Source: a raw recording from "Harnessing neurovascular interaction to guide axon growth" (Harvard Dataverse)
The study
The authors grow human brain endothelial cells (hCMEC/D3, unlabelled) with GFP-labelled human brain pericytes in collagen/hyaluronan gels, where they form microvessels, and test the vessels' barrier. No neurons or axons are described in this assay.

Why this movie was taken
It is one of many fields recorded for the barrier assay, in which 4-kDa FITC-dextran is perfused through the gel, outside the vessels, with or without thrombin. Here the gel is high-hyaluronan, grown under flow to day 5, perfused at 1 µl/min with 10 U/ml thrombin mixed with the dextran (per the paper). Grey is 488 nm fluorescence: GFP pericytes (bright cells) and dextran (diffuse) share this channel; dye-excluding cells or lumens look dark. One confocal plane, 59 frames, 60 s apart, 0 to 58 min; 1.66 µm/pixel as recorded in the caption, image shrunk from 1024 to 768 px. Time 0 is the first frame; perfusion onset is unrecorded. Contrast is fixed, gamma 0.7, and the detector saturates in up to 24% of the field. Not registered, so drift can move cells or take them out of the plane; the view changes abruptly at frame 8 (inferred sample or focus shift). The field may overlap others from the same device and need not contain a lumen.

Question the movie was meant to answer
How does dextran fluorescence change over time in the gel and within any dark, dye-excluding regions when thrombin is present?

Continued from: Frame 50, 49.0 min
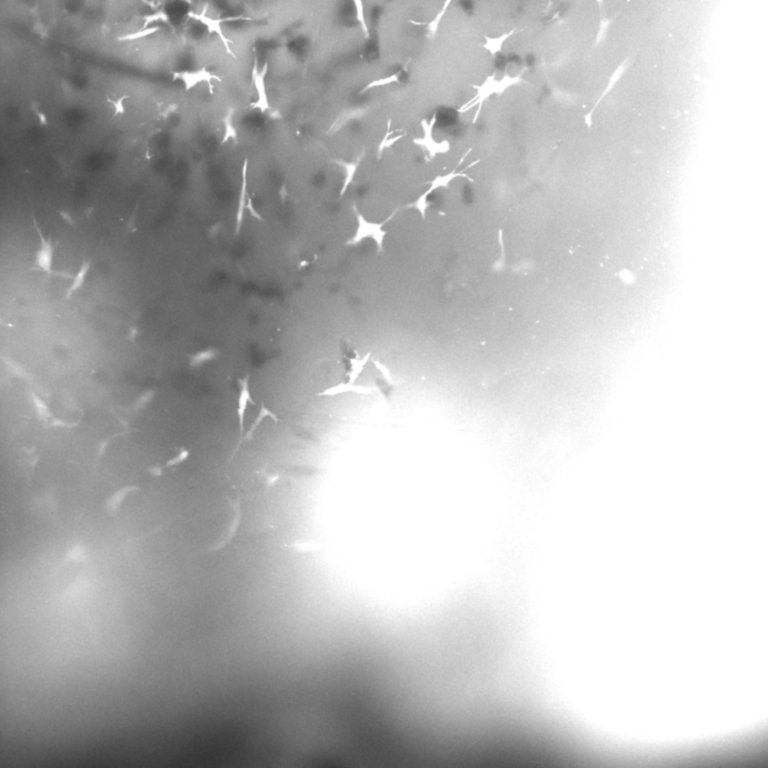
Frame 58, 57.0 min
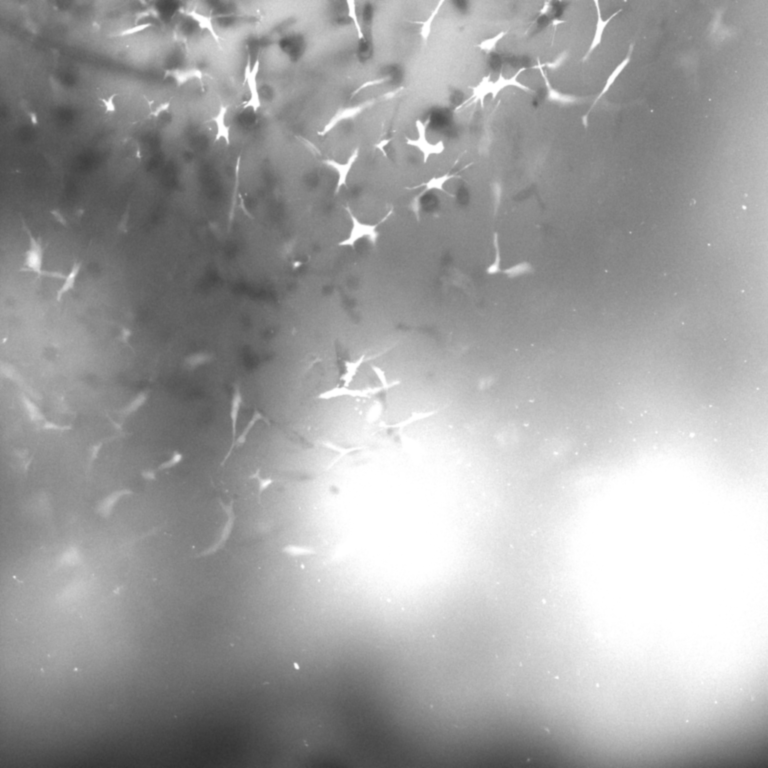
The second dextran surge was brief in the fluid, but it loaded the gel. The saturated fluid area roughly halves by 50 min, shrinks more slowly until about 53 min, then nearly levels off. Particles keep being replaced and the large bright body is gone by 50 min, as expected if flow carries both dye and debris away. The sparse flank loses most of its added haze by 50-51 min, so part of the glare at 49 min was probably stray light or dye in moving fluid. Deep gel on the flank side does the opposite: it goes on brightening while the glare falls, peaks at 50-51 min roughly 40-50% above its earlier level, and at 57 min is still 20-35% above it. Stray light would fade with the glare, so this delayed, lasting rise is best explained by dextran entering the matrix. Only the farthest gel barely changes.

As the glare beside the marginal pericytes recedes, branched pericytes emerge with processes already formed. Elsewhere, some pericytes sharpen and others blur as the bed goes on shifting back by about 10-20 µm, again fitting gel movement over outgrowth or contraction.

Flank dark bodies stand out again, and bodies in the newly loaded gel stay dark, so the fresh dye did not fill them. A few round bodies show slightly lighter centres, but focus could produce this. Fifty minutes after the main arrival, no leak or clear thrombin response is visible, and a lumen remains unconfirmed.

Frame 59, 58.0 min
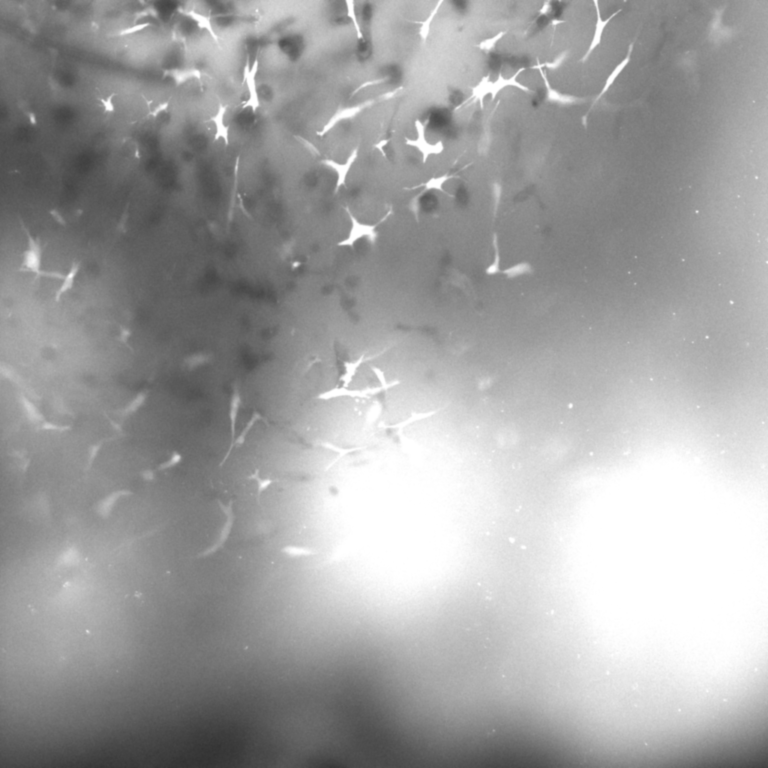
Dextran supply and redistribution are again close to balance. Both bright pools, the flank haze and the deep-gel haze hold nearly steady, so clearance of the second surge has slowed to a change too small to see in one minute. Fluid is still moving, because almost every particle beyond the pericyte margin is replaced, while the puncta clustered beside a marginal pericyte stay put, probably as fragments stuck to the cell or gel.

The pericytes shift together by only a few micrometres and keep their processes. The gel has moved back far enough that the slice now resembles the one seen at about 15-18 min, and several stellate and spindle pericytes can be recognised with much the same form. That argues against strong pericyte contraction over those 40 minutes or after the second surge. The band and round bodies remain darker than the gel. Bodies recognisable at both times are still at about three quarters of the brightness of adjacent gel, although that gel has itself brightened. The lighter centre of one body beside a stellate pericyte was already there at about 14 min, so it is not a late leak.

Over the whole movie, dextran entered the gel in pulses but did not visibly fill these dark regions. Without a confirmed lumen or a matched thrombin-free comparison, this shows dye exclusion by probable cells, not an intact barrier or thrombin resistance.

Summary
Flow and diffusion carry 4-kDa dextran, with thrombin, through a gel of GFP pericytes and unlabelled endothelial cells; a closed endothelium should slow dye entry into any lumen. At 0 min the matrix was almost dye-free. A faint forerunner came by 2 min and the main supply at 7 min, filling the open fluid within a minute. Supply then fluctuated, with rises around 11-12, 21-24 and 31 min and a strong surge at 49 min that cleared partly by 57 min. The main surges occur in the same minutes in three other fields with the same gel and treatment labels, so they reflect supply and not local cells. Dye revealed dark bodies and a dark band, clear by 25 min, probably endothelial cells or cords.

The gel or focal plane moved one way until about 25 min, fastest from 8 to 14 min, paused, and moved back from about 31 min. The slice before 8 min was lost, but the one seen at about 15-18 min largely returned by 58 min. Pericytes recognised at both times keep much the same form, so strong contraction is unlikely; a modest response could be missed.

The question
Partly answered. Gel fluorescence rose steeply at 7-8 min, climbed until about 32 min, then held steady. After the 49 min surge, deep gel on the flank side peaked a minute or two later than the fluid and stayed 20-35% higher at 57 min, which indicates dye entering matrix; the farthest gel barely changed. Dark regions did not visibly fill: bodies matched between 14-19 and 58 min stayed at about three quarters of the brightness of adjacent gel, even as that gel brightened. Barrier permeability is not answered: no lumen is confirmed, dye input varied, stray light contributes and the detector saturated. In a thrombin-free static gel of the dataset, dark bodies also stay dark and some have patchy lighter interiors, so neither feature identifies a thrombin effect; that gel differs in culture, magnification and dye input. Persistent darkness therefore shows neither an intact barrier nor thrombin resistance.

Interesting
1. Pericytes lie against dark bodies (14-58 min), suggesting pericyte-endothelial contact. Proximity is clear; identity and contact are uncertain, since both may simply overlap in depth. Test with CD31, PDGFRβ and laminin staining in z-stacks, comparing contact frequency with randomised positions.

2. A body beside a stellate pericyte has a dark rim and lighter centre at 58 min, and already had one at 13-16 min, before it drifted out of focus. It could be a small lumen holding dye early, or a cell with an uneven interior. A second body, at the tip of a spindle pericyte, looks dark at 14-18 min but has a lighter spot by 48-58 min; slight entry or focus could explain it. Confidence in a lumen is low. Test with z-stacks, a membrane label and a second, larger dextran in another channel.

3. By 31 min, part of the deep gel is brighter than the zone between it and the pool where dark bodies cluster, while the farthest corner stays dim. Cells may displace dye, matrix density may vary, or dye may arrive by another path. The pattern is clear; its cause is not, as stray light contributes. Test with photobleaching recovery, hyaluronan staining and cell-free gels.

